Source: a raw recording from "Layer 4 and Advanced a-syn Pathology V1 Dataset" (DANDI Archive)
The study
Alpha-synuclein preformed fibrils, which seed Lewy-like aggregates, were injected into mouse primary visual cortex (V1), and neuronal calcium was imaged there in vivo months later: in layer 4 of one mouse line at 3-6 months, and in Thy1-jRGECO1a mice at an advanced stage, 11-13 months.

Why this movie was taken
It is one of many runs, with or without visual stimulation, collected to follow V1 activity; nobody chose it for what it shows. It is a spontaneous run (no visual stimulation is listed) in live mouse 1223, 12 months after injection; whether it received fibrils or was a control is not stated. Two-photon imaging of jRGECO1a, a red calcium indicator in excitatory neurons that brightens when they fire; it does not label aggregates. Left: fluorescence. Right: rise above each pixel's 30th percentile in this clip, black 0% to white +27%; fine speckle is noise and embossed edges are tissue motion. The clip covers 59.6 s of a run of about 300 s, 0.4 s per frame (4 raw frames averaged, then smoothed over neighbouring frames, so brief events are blurred). Frames were rigidly aligned; bleaching was not corrected. Scale and depth are not given.

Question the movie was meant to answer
Is there spontaneous calcium activity in this field, and if so, where, when and how is it patterned?

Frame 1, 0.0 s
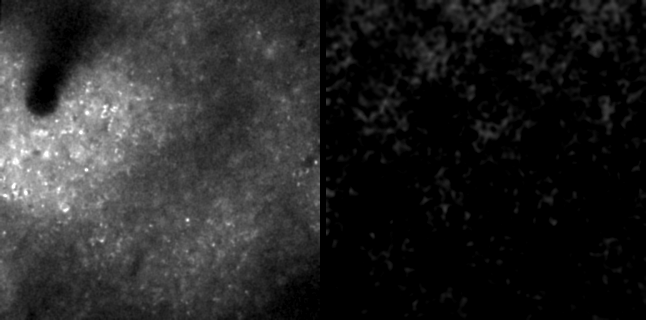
Excitatory neurons of mouse primary visual cortex carry jRGECO1a here, within a felt of dendrites and axons (neuropil). When such a neuron fires, voltage-gated channels admit calcium, which binds the indicator and brightens it; pumps and buffers then clear the calcium over hundreds of milliseconds. Without visual stimulation, firing comes from recurrent cortical and thalamic input shaped by arousal, so the run tests whether these cells fire sparsely, in synchrony or hardly at all. In other work, alpha-synuclein seeding has disturbed synapses and excitability, but this animal's treatment is unknown.

The network looks quiet at this moment: no soma or process stands clearly above its own baseline, and only faint speckle appears, slightly denser near the top of the field. That could be weak neuropil calcium, but noise, small tissue movement or not-yet-bleached indicator would look similar. The resting tissue is uneven, with neuropil brightest around the blunt end of a dark, unlabelled channel, probably a blood vessel that excludes or shadows the indicator. Compact bright puncta in this patch do not light up in the activity map, so they are probably stable sources such as indicator stored in lysosomes (known for jRGECO1a) or lipofuscin in an aged brain, rather than firing cells.

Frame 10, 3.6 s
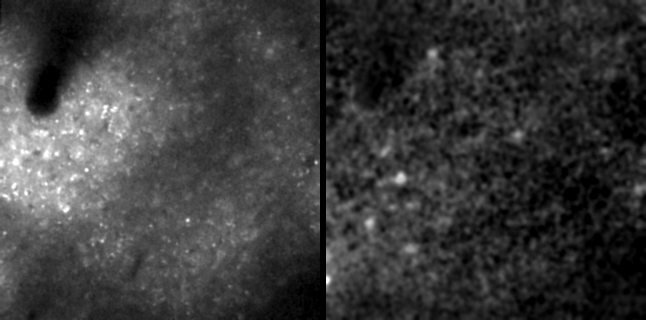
The network is sparsely active rather than silent: different small sites brighten in turn, with no wave or field-wide burst resolved at this frame rate. At the far margin of the bright patch, one cell lights up from 1.6 s, peaks near 2.0 s at about 24% above its surroundings and has faded by 2.8-3.2 s, as expected if a brief spike burst let calcium in and pumps then cleared it. In the fluorescence it fills in as a small ring, so it is probably a soma whose nucleus excludes the indicator. By 3.6 s that cell is quiet, while several others rise within a frame or so, mostly in the bright patch and toward the lower left edge. Some of these could be dendrites crossing the plane.

The neuropil between them also rises weakly, falls by 2.4 s and rises again at 3.6 s. This may reflect shared synaptic input recruiting a few cells together. However, the light from the vessel shadow rises by a similar fraction at 3.6 s, so out-of-focus light or slight axial movement could contribute, and one such rise does not establish synchrony.

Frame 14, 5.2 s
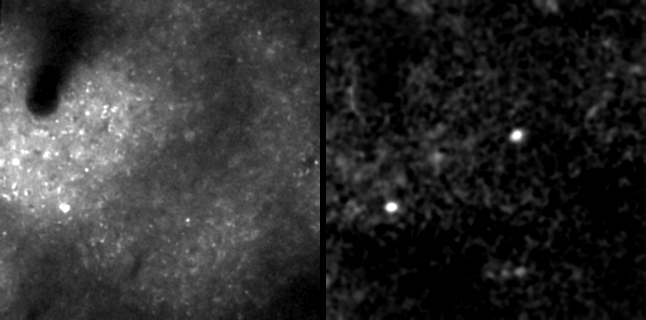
A loosely synchronous bout of activity passes through the network and narrows to two sustained sources. At 4.0 s the sites that began rising at 3.6 s peak together, several in the bright patch and others beyond it, while the neuropil also rises. Most fade by 4.8 s and the neuropil is low again by 5.2 s, which strengthens the case for brief shared synaptic drive, although slight tissue movement may contribute.

Two sources outlast it. One, away from the patch, climbs from 3.6 s and appears in the fluorescence as a filled disc, probably a soma. The other, at the patch's lower edge, joins only at 4.4 s and peaks near 4.8 s. Both remain bright at 5.2 s, so these cells probably fired longer bursts, and calcium entry kept pace with clearance.

The second source is a cell that also carries bright puncta at rest. As it fires, the dimmer space between the puncta brightens by about 40-55%, while the brightest punctum hardly changes. This fits a soma whose cytosol responds around inert deposits; in other work, jRGECO1a collects in lysosomes as fluorescent, non-responsive puncta (PMC4846379).

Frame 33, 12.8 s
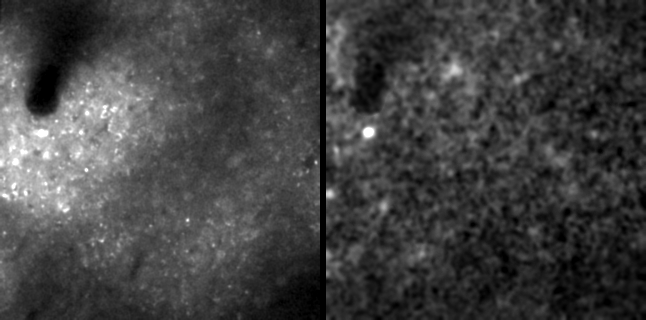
Cells take turns firing, with a brief, mostly local bout in the patch between them. Both sustained sources are back near baseline by 6.4 s, when nearly the whole field is quiet, so calcium clearance caught up once their bursts ended. A compact source just below the vessel's blunt end is then active at 7.6 s, back at baseline at 8.8 s and bright again at 12.8 s. This cell or process probably fired two separate bursts about 5 s apart.

In between, neuropil in the bright patch rises at 10.0 s along with several small sites there. The strongest of them, deeper in the patch than the earlier lower-edge cell, peaks at 10.4 s near 40% above its surroundings and is gone by 11.6 s. Local synaptic drive would explain such a grouping.

The neuropil rises over most of the field at 12.8 s, perhaps from shared synaptic input, yet only one source fires strongly. The vessel shadow gains a similar fraction of light, so this rise is not clearly confined to labelled tissue, and horizontal bands at 8.8 s suggest that movement also alters the broad signal. The compact, recurring transients remain the firmer evidence of firing.

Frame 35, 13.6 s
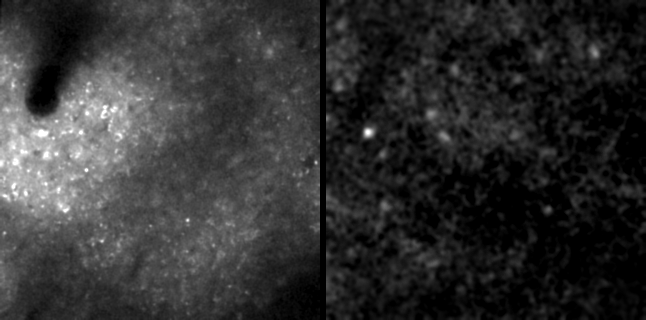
The second burst of the cell or process below the vessel's end is ending: its signal stays strong through 13.2 s, then shrinks and dims by 13.6 s without reaching baseline. Spiking has probably slowed or stopped, leaving pumps and buffers to clear the calcium.

The shared neuropil signal also subsides, mostly between 13.2 and 13.6 s, and earlier in the lower part of the field than around the bright patch. Fading synaptic drive would explain this. However, light from the vessel shadow rises and falls by as large a fraction as the patch does, about 6% at 13.2 s. Out-of-focus light or tissue settling could therefore account for part of the change.

Weaker sources replace one another meanwhile. A site right beside the earlier lower-edge cell peaks at 13.2 s and fades. In the patch's far side two sites become distinct by 13.6 s, one of them where the ring-shaped cell fired at 1.6-2.4 s, so that cell has probably fired again, though more weakly. A distant faint disc, probably a soma, appears too. Their staggered timing suggests loose recruitment rather than a synchronous burst.

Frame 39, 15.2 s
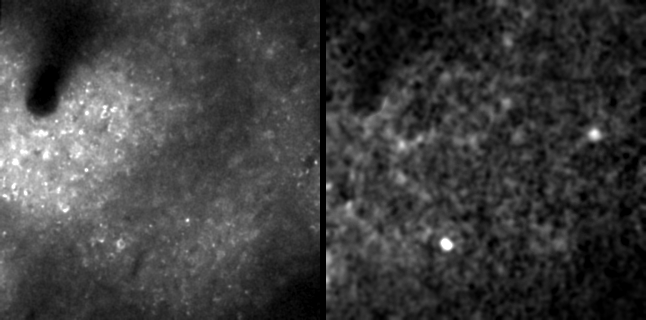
Firing passes between cells, and one that fired earlier joins in, with a near-silent moment between handovers. The source below the vessel's end is back at baseline by 14.0 s, its calcium now cleared, and the distant disc fades by 14.4 s. Meanwhile a source beyond the patch climbs from 13.6 s, peaks at 14.4 s and is nearly gone by 15.2 s. It lies where the disc-shaped soma fired for over a second from 4.0 s, so this is probably the same neuron giving a second, weaker burst about 10 s later. Two weak sites inside the patch fade more gradually.

At 14.4 s the neuropil is low. A cell below the patch then turns on within one frame, and by 15.2 s it gives the strongest signal here. Its fluorescence brightens as a small ring, suggesting a soma with indicator excluded from its nucleus, and the continued rise suggests a spike burst. A second, distant source follows slightly later.

The neuropil rises across the field only at 15.2 s, after this cell had begun firing. Shared drive may contribute, but bright edges beside the vessel point to tissue movement too.

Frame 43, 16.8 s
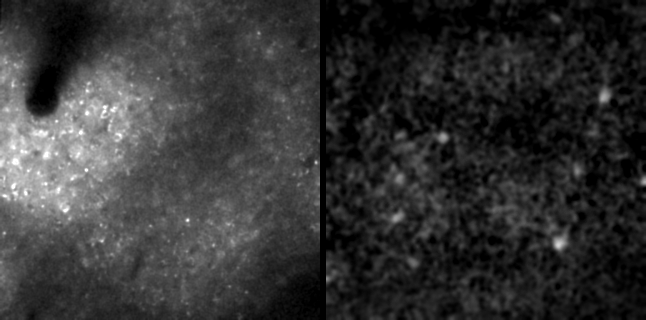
A brief, loosely shared bout now crests and breaks up, and firing passes to other cells. The neuropil peaks at 15.6 s, then sinks through 16.8 s. Around that crest an angular source beside the ring-shaped cell, an elongated one in the patch and a distant one beyond the vessel brighten together, as shared synaptic drive would produce. The ring-shaped cell itself dims from 15.6 s and is back near baseline by 16.4 s, so its burst was probably short and its calcium was cleared within about a second.

The next sources outlast the neuropil fall, so a field-wide brightness change cannot explain them. As the distant source that followed the ring-shaped cell fades, its neighbour rises from 16.0 s, and another source below them strengthens and remains active at 16.8 s. In the patch, the elongated signal, perhaps a dendrite segment, fades while a compact spot beyond its far end emerges. That spot is where a soma fired at 1.6-2.4 s and again near 13.6 s, so this is probably a third event of that neuron. Whether the elongated signal belongs to it is unresolved, and propagation along a dendrite remains a guess.

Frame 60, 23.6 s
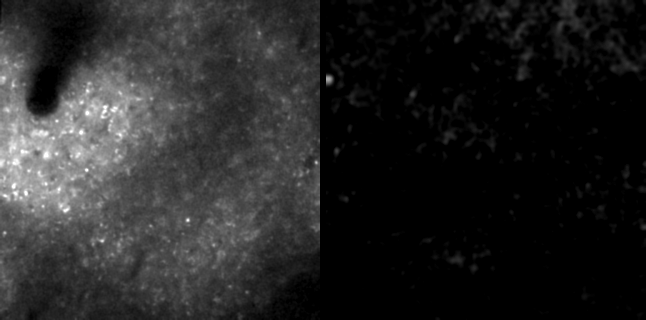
The network drops to its quietest stretch so far, and firing is reduced to a few scattered cells. The sources active at 16.8 s are nearly all gone by 18.0 s, so their calcium was cleared, and by 19.2 s almost nothing stands above baseline. A compact source far beyond the vessel stays active from 16.8 to 19.2 s, strongest near 18.4 s, disappears at 20.0 s, flares at 20.8-21.2 s and is gone by 22.4 s. This cell or process probably fired again after a pause. An angular source near the patch is active only at 20.0-20.4 s.

At 22.4 s the site below the vessel's end brightens once more, fitting a third burst of the earlier cell. However, the vessel's edge brightens too and dark spots open in the patch, so tissue movement may contribute both to this signal and to the field-wide rise. A compact spot in the lower patch is bright at 22.8-23.2 s. By 23.6 s the broad rise has collapsed, leaving one strong source at the field's edge. It has been active since 22.4 s and is already declining, so it probably marks a cell or process clearing calcium after a burst lasting about a second.

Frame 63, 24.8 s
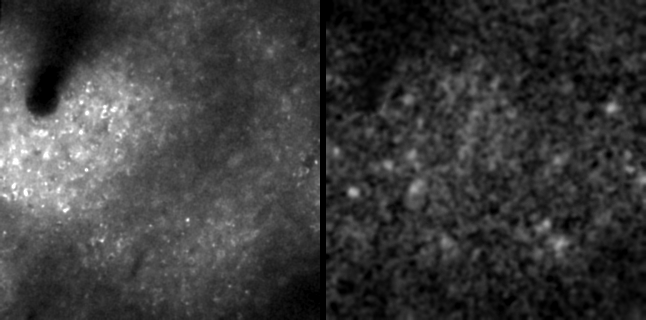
The network leaves its lull and enters a shared bout, with weak neuropil signal rising first and individual cells standing out after it. Neuropil calcium returns in separate patches at 24.0 s, extends across most of the field by 24.4 s and is stronger at 24.8 s, while the vessel shadow changes much less. A neighbouring pair of sources far beyond the patch emerges at 24.4 s. By 24.8 s several others join them, including an oval one at the patch's lower edge, brighter at one end. It could be a soma, or a cell body overlapping a process, and it lies well away from the ring-shaped cell of 15.2 s and from the lower-edge cell of 4.8 s.

Synaptic drive that depolarises many processes and pushes a few cells past spike threshold would give this order, the reverse of the bout at 15.2 s. Tissue returning to the focal plane could explain part of the broad rise, but less easily the distinct cells.

The source at the field's edge decays over 23.6-24.4 s rather than vanishing, as expected of calcium clearance.

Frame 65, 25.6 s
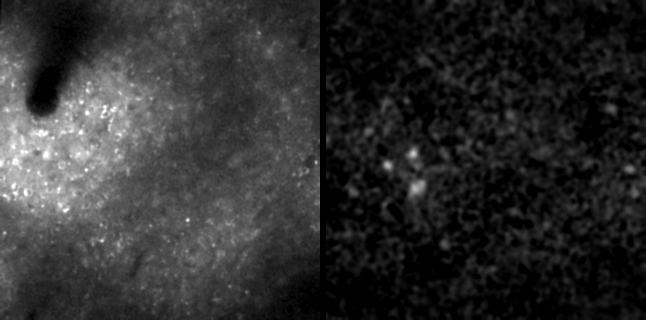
The shared bout breaks up, and firing narrows from scattered cells to a local trio in the bright patch and at its lower edge. The distant pair is already fading at 25.2 s, just as two compact sources in the patch and the upper end of the oval one reach their peak. By 25.6 s the neuropil has dropped sharply and most distant sources are faint, but the trio is still well above baseline. These neurons or processes were probably recruited late in the bout, and their calcium is only partly cleared. One of them also lit up in the patch's bout at 10.0 s, so it may be a regular recruit. Their persistence shows that the field-wide fall, whether from fading synaptic drive or tissue movement, does not account for their signal.

The lower part of the oval source fades while its upper end brightens, so a cell body and an adjacent process may overlap there. A faint line extends from beside it in successive frames, possibly a dendrite, but its connection to the source is unresolved. The ring-shaped cell below the patch rises weakly at 24.8-25.2 s, which confirms that it is a separate cell.

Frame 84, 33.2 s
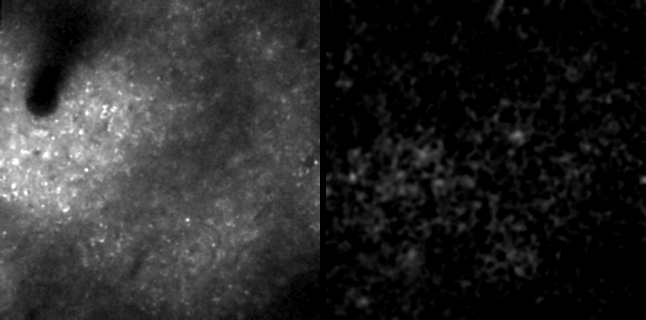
Firing keeps changing hands, and its strongest transient here comes when the surrounding network is almost silent. By 26.8 s the calcium of the patch trio has been cleared, while a source near the field's far edge, faint at 25.6 s, is now strong, so the earlier bout did not fade uniformly. Both it and a second distant source are gone by 28.0 s, when the neuropil rises and two other compact sources appear.

At 29.6 s the neuropil is near its lowest, yet one cell off to the side of the vessel flares from 29.2 to 30.0 s, about 40% above its surroundings, and fills in as a disc in the fluorescence, probably a soma after a strong spike burst. A field-wide movement or brightness change would not single it out, so strong firing need not accompany a neuropil rise. It is dark by 30.8 s.

At 32.0 s the neuropil and several sources, mainly in the patch, rise again, including a site that also lit up in the bout at 4.0 s. By 33.2 s these have faded, but a site beyond the patch stays weakly active from 32.0 to 33.6 s. It is where the disc-shaped soma fired at 4.8 and 14.4 s, so this is probably a third, weaker event of that neuron. The neuropil around the patch lingers faintly, from local synaptic drive or uneven tissue movement.

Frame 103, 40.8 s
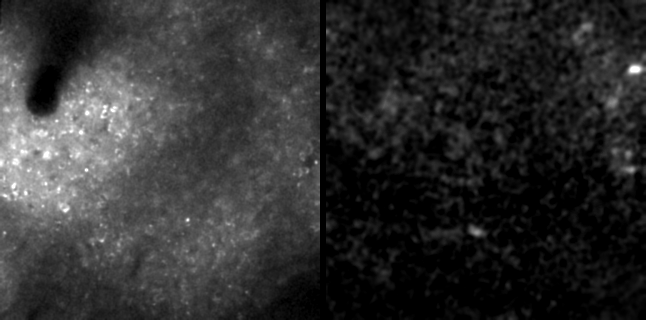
After a near-silent pause, the network recruits a few strongly firing cells, and activity passes from one to another. Weak neuropil calcium and scattered sources beyond the patch at 34.4 s are gone by 35.6 s, when hardly anything exceeds baseline. Weak sites return at 36.8 s, and one inside the patch, part of the trio of 25.2 s, brightens at 37.2 s while the neuropil is still almost dark.

The cell at the patch's lower edge, which fired at 4.8 s, then starts at 37.6 s and is near its peak through 38.4 s. A cell far across the field follows it, peaks at 38.4-38.8 s at more than 50% above its surroundings and appears as a ring in the fluorescence, so it is probably a soma. Both are dimmer but visible at 39.6 s, and the distant one leaves a trace at 40.8 s, which suggests a spike burst followed by clearance, perhaps with a few later spikes. Another cell, weak at 36.8 s and absent at 38.4 s, fires strongly at 39.6 s, alongside several others. By 40.8 s it has been replaced by a different cell near the same edge of the field.

The diffuse rise is less informative: by 40.8 s faint speckle also reaches the vessel's shadow, so noise or movement probably contributes.

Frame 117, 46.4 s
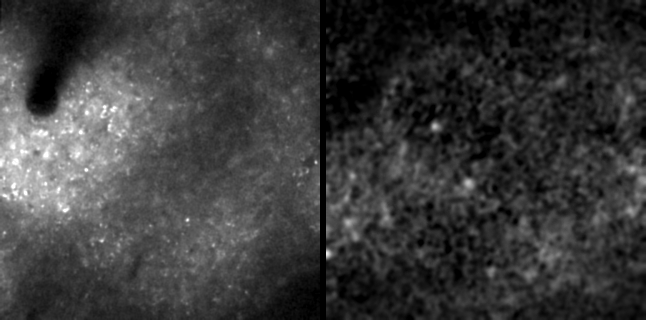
Firing keeps passing between cells, first against a quiet background and then within a weak bout. By 41.6 s the strong sources near the far edge have mostly cleared their calcium, and two weak neighbours appear at the patch's lower edge. An elongated source beyond the patch then fires strongly at 42.0-42.4 s. At 42.4 s the site below the vessel's end flares, is still bright at 42.8 s and dark by 43.6 s. Since the patch neuropil around it was near its minimum, this is probably another short burst of the repeatedly active cell there. The far-edge ring-shaped cell, strong at 38.8 s, returns weakly from 42.4 s and strengthens at 44.4-44.8 s, suggesting renewed firing.

At 44.4 s neuropil and several compact sources rise together, then mostly fade by 45.6 s. A source in the patch and one just beyond it stand out at 46.4 s as the neuropil rises again. The diffuse signal favours the lower field at 42.0-42.8 s, the upper at 45.6 s and the middle and lower at 46.4 s. These zones last about a second, many scans long, and some of their boundaries run obliquely, so a single movement during scanning does not explain them. Regional neuropil activity or a slow tilt of the tissue remain possible.

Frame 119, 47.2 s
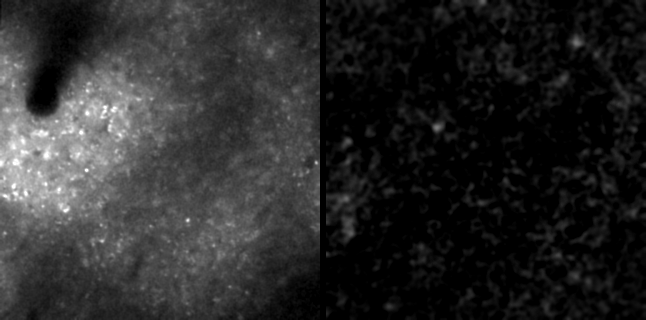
The weak bout ends and the network drops back towards silence, leaving two compact sources that follow their own time course. Neuropil signal dips by 46.8 s and collapses by 47.2 s across the whole field, the middle and lower parts losing most because they had risen most. Fading synaptic drive would produce this, although tissue settling could too.

A patch source is still bright at 46.8 s and only partly faded at 47.2 s, as expected of calcium clearing after a short burst. It lies among puncta bright at rest, so a small shift could add to it. Its companion from 46.4 s, just beyond the patch, is nearly gone by 46.8 s. A distant source far beyond the vessel emerges at 46.8 s and holds while the field dims, so it probably fired as the bout was ending. It lies where a cell fired strongly at 39.6 s, so the same neuron has probably been recruited again, this time more weakly.

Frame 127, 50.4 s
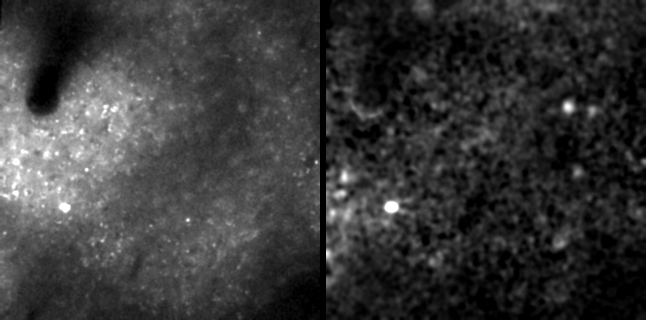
The network falls almost silent, then starts a new bout whose late recruit fires harder than any cell near it. By 47.6 s nearly all sources have faded, so little calcium remains above baseline. During this lull, at 48.0-48.4 s, the cell that flared at 29.6 s brightens again weakly, so it seems able to fire when its surroundings are quiet. Neuropil signal returns at 48.8 s, mainly in the middle and lower field, along with a few weak sources. One in the lower patch, also active at 4.0 and 32.0 s, strengthens at 49.2 s and is gone by 50.0 s, while one far beyond the patch lasts through 50.0 s and then fades, so these cells probably had bursts of different length.

The cell at the patch's lower edge, active at 4.8 and 38.0 s, appears at 50.0 s. By 50.4 s it reaches the top of the activity scale and brightens strongly in the fluorescence, suggesting a spike burst with calcium entry still outrunning clearance. A small shift of its bright puncta would hardly produce so large a gain in one place. A distant pair also turns on by 50.4 s; its brighter member shows as a faint disc, probably a soma. The bright rim at the vessel's end suggests that movement contributes to the broad rise, and perhaps to the new sites among the patch's puncta.

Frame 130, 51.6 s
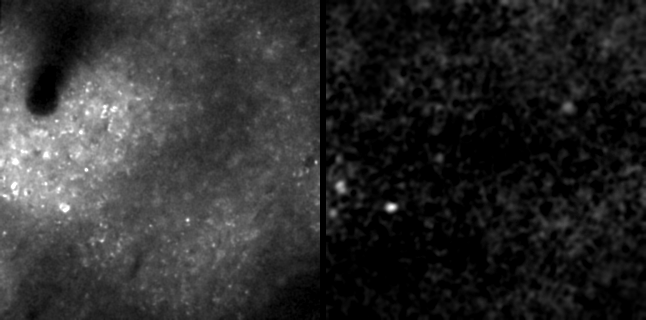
The bout ends, and its strongly recruited cells now clear their calcium at nearly the same time. The cell at the patch's lower edge holds at the top of the activity scale from 50.4 to 51.2 s, then dims clearly by 51.6 s, so calcium entry probably kept pace with clearance until spiking slowed. As it dims, its bright resting puncta re-emerge around a darker centre. The gain was in the space between the puncta, supporting a soma whose cytosol fired around inert deposits. It is not the ring-shaped cell of 15.2 s, which lies farther below the patch and stays quiet here.

The brighter member of the distant pair peaks near 50.8 s and is faint by 51.6 s, while its weaker neighbour fades slightly earlier. Their overlap with the lower-edge cell fits shared drive, although one coincidence cannot establish coupling.

The neuropil drops from 50.8 s while these cells stay bright, so its fall does not set their timing. The vessel's bright rim disappears with it, implicating settling tissue. A source at the field's edge flares at 50.8 s and fades, but movement makes it and the shifting patch sites nearby less certain.

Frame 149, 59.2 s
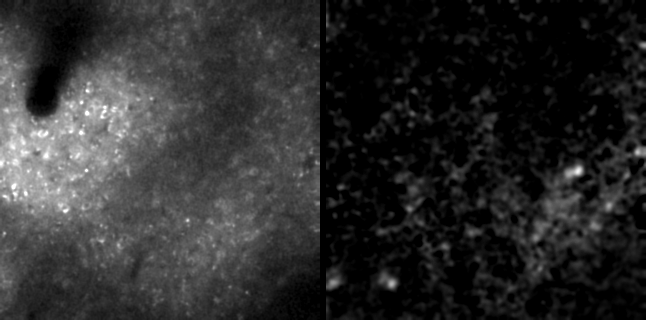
Firing keeps passing between scattered cells until the tissue slips out of focus. The cell at the patch's lower edge is still bright at 52.8 s, so its dimming at 51.6 s did not end its activity; it is nearly dark at 54.0 s and back at 54.8-55.2 s, probably from repeated bursts.

Far beyond the patch, a hazy cluster with compact cores forms from 53.2 s and is clear by 53.6-54.0 s. The haze may be dendrites or local neuropil. A source at the field's near edge then peaks at 54.4 s, and a ring-shaped soma below the patch at 55.2 s. A patch source near the edge builds from 55.2 s and holds.

Between 56.8 and 58.0 s fine detail blurs to about 60% of its usual sharpness, and by 58.0 s most of the field is 3-7% dimmer, so the tissue probably moved axially. Three sources flaring at the distant cluster at 56.8-57.2 s, and the lower-edge signal at 57.6 s, could therefore be somata brought into the plane rather than firing. The patch source was bright before the slip and outlasts it, so it more probably reflects sustained calcium. Focus then recovers, the patch source fades by 59.2 s, and new cells are active at 58.8-59.2 s.

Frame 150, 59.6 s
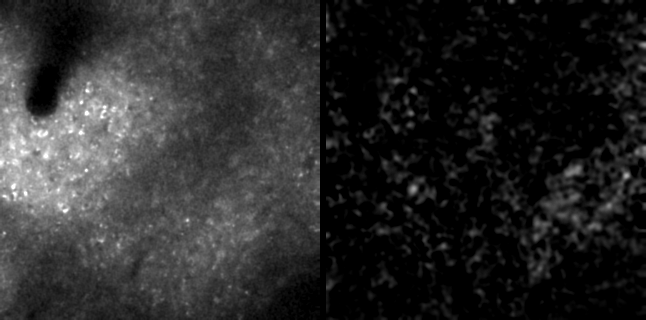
The small set of cells active at 59.2 s is already shutting down, and the clip ends with weak activity concentrated far beyond the patch. The strongest source there, which has two adjoining parts, drops to roughly half its brightness but stays visible, as expected when spiking stops and pumps and buffers are still clearing calcium. Two sources below the patch fall close to baseline. They were already past a peak at 58.8 s, and in Thy1-jRGECO1a mice the signal halves within 110-180 ms of a response peak (PMC6181368), so ordinary clearance is fast enough to explain this.

Around the fading source, a diffuse haze persists while neuropil elsewhere thins, so the signal is not a uniform brightness change. It may reflect local synaptic drive or dendrites, and it overlaps the region of the earlier hazy cluster, but the tissue has only just returned to focus. One small spot beyond it and one at the patch's lower edge brighten slightly, too weakly to count as clear firing. The handover between scattered cells thus continues to the end without field-wide synchrony.

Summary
Excitatory neurons in V1 fire without a stimulus when recurrent and thalamic input pushes them past threshold. Calcium enters, jRGECO1a brightens, and clearance returns it to baseline. Over 59.6 s, small sets of cells or processes took turns doing this. Several of the strongest sources fill in as discs or rings, as somata with indicator-free nuclei would.

Loose bouts, in which several sources and the neuropil rose together, crested near 4.0, 15.6, 24.8, 46.4 and 50.8 s; the neuropil also rose at 12.8 s with one strong source. Near-silent pauses fell around 6.4, 19.2, 23.6, 29.6, 35.6 and 47.6 s. A source below the vessel's end was active at 7.6 and 12.8 s, fading by 14.0 s, and probably again at 22.4 and 42.4 s. A probable soma at the patch's lower edge fired at 4.8, 38.0 and 50.4-51.2 s, and again near 55 s; the ring-shaped cell of 15.2 s, below the patch, is a different one. A disc-shaped soma beyond the patch fired at 4.8 and 14.4 s, and weakly near 32-33 s. One cell to the side of the vessel flared at 29.6 s while the neuropil was near its lowest. From 56.8 to 58.0 s the tissue slipped out of focus, so the sources and the dimming seen then are unreliable.

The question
Yes, spontaneous activity is present, and the movie answers the question partly. Where: compact sources are scattered through the bright patch, along its lower edge and far beyond it. When: they appear throughout, most standing clearly above baseline for about 0.4-1.2 s (the smoothing blurs brief ones). Pattern: activity is sparse, recurrent and loosely grouped, with no wave or field-wide burst resolved at 0.4 s per frame. The isolated source at 13.6 s, the trio at 25.6 s, the flare at 29.6 s and the lower-edge cell at 50.4-51.6 s show this best; 47.2 s shows a lull.

Neuropil synchrony remains unresolved. Before the late slip, the broad rises come with little in-plane shift or loss of sharpness, which argues against large movement. However, light from the vessel shadow sometimes rises by a similar fraction, so small axial movement or out-of-focus light could contribute. Spike counts, exact cell identities and any effect of alpha-synuclein cannot be read from this clip.

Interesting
1. Many sites fire more than once: about half of those that clearly brighten do so at least twice. Those at the patch's lower edge, below the vessel's end and beyond the patch may be unusually excitable cells or favoured network members. Confidence is moderate, since neighbouring sources could be confused. Segmenting cells over the full 300 s and comparing event rates with shuffled data would test it.

2. Strong firing can occur while neuropil nearby is low (29.6, 42.4 s), and cells can outlast its fall (25.6 s). The 29.6 s cell brightens again weakly in the lull at 48.0 s. Local or intrinsic drive may matter alongside shared input. The separation is fairly sure, its cause is not. Neuropil-corrected traces, with axial motion tracking plus pupil and running records, would help.

3. A hazy group far beyond the patch forms at 53.2-54.0 s, and haze in an overlapping region persists at 59.6 s. It could be a local ensemble or the dendrites of one neuron. Confidence is low, and the flares there at 56.8-57.2 s coincide with the loss of focus. Faster volumetric imaging with sparse labelling could separate these.

